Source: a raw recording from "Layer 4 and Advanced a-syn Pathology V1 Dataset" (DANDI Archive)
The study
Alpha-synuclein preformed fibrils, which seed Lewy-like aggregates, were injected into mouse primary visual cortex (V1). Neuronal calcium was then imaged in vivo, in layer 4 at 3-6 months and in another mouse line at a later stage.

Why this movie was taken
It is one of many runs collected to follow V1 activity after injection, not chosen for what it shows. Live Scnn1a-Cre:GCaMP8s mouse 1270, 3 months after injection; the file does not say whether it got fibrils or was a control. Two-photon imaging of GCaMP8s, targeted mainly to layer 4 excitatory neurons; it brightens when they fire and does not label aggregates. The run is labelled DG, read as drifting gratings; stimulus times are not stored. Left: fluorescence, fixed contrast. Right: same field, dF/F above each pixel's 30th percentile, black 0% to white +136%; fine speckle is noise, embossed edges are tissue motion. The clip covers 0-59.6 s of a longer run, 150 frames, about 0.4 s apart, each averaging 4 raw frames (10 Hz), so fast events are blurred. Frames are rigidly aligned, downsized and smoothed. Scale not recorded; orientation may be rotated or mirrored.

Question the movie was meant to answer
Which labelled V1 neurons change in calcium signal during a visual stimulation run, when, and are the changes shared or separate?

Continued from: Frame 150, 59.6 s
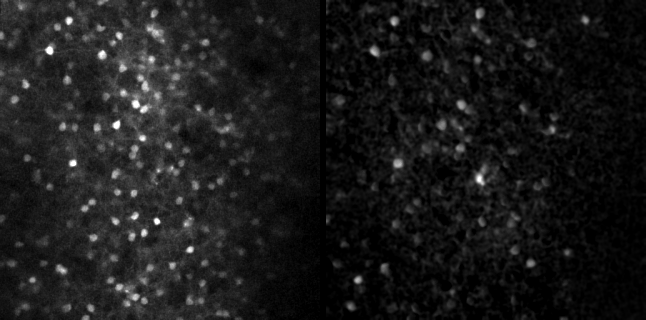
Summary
Visual and internal-state inputs probably drive these V1 neurons. Spiking admits calcium, GCaMP8s brightens, and the signal falls as calcium is cleared, so responses lasting seconds probably need continued firing. Activity passed among small, changing subsets throughout the minute. One of two touching neurons led at 5.6 s and its partner was the brighter of the two by 10.0 s. A lower-field cell held calcium from 12.8 to about 18.0 s, a row of neighbours responded in overlapping turns at 18.4–20.4 s, and a mid-field neuron burst at 22.0 s, staying high to about 28 s. A lower-cluster neuron led at 35.6 s. Another neuron responded near 42, 46, 54 and 58 s, more weakly near 50 s, and two small neighbours took turns at 56.4–59.6 s. Strong bursts often lit fine processes, probably dendrites, that dimmed before the soma. Signal between somata rose and collapsed repeatedly, probably through shared neurite activity. Tissue movement contributed, most near 15–17 and 54–58 s.

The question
The movie answers this partly. It shows which cells change and when, to within about 0.4 s. Most strong somatic responses are separate or staggered: different neurons lead at 5.6, 24.0, 35.6 and 59.6 s, and the touching pair responds in sequence between 5.6 and 10.0 s. Some changes are shared: glow spreads between somata near 2.4, 22.8, 33.6 and, with much movement, 53.6 s. The broad lulls at 24.0–24.8, 32.0–32.8, 36.0–37.6 and 48.0–49.2 s are probably shared too. The cells stay aligned in them and the background falls to nearly the same floor each time, so focus is an unlikely cause, although a brief brightness change is not excluded. Without stimulus times, no response can be assigned to a grating, and neither tuning nor a synuclein effect can be judged.

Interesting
1. One neuron responds about every 4 s from 42 to 58 s, with processes on both sides of its soma brightening in its stronger bursts. Field-wide signal also has a 4 s component (p about 0.01 at that period, 0.09 allowing for a search over periods). It is much clearer in another mouse's grating run and not detected in a later spontaneous run of this mouse. Trial timing could cause it; a slow internal rhythm or chance remains possible. Align the whole run to stimulus times and compare with grey-screen recordings.

2. Touching or adjacent neurons often respond in turn (4.8–10.0, 18.4–20.4, 56.4–59.6 s). This may reflect mixed tuning, since nearby mouse V1 neurons are only weakly clustered by preference [PMC4974656], or shifting local input. I am confident of the staggering but not of its cause. Measure each cell's tuning, subtract neuropil signal, and test whether the order repeats across trials.

3. Signal between somata once moved across the field, from lower to upper at 38.4–41.6 s, though at 22.8 s it peaked everywhere together. Regional input or arousal could do this, but confidence is low from a single case. Record running, pupil size and a calcium-insensitive red marker: real activity should change GCaMP8s without changing the marker.

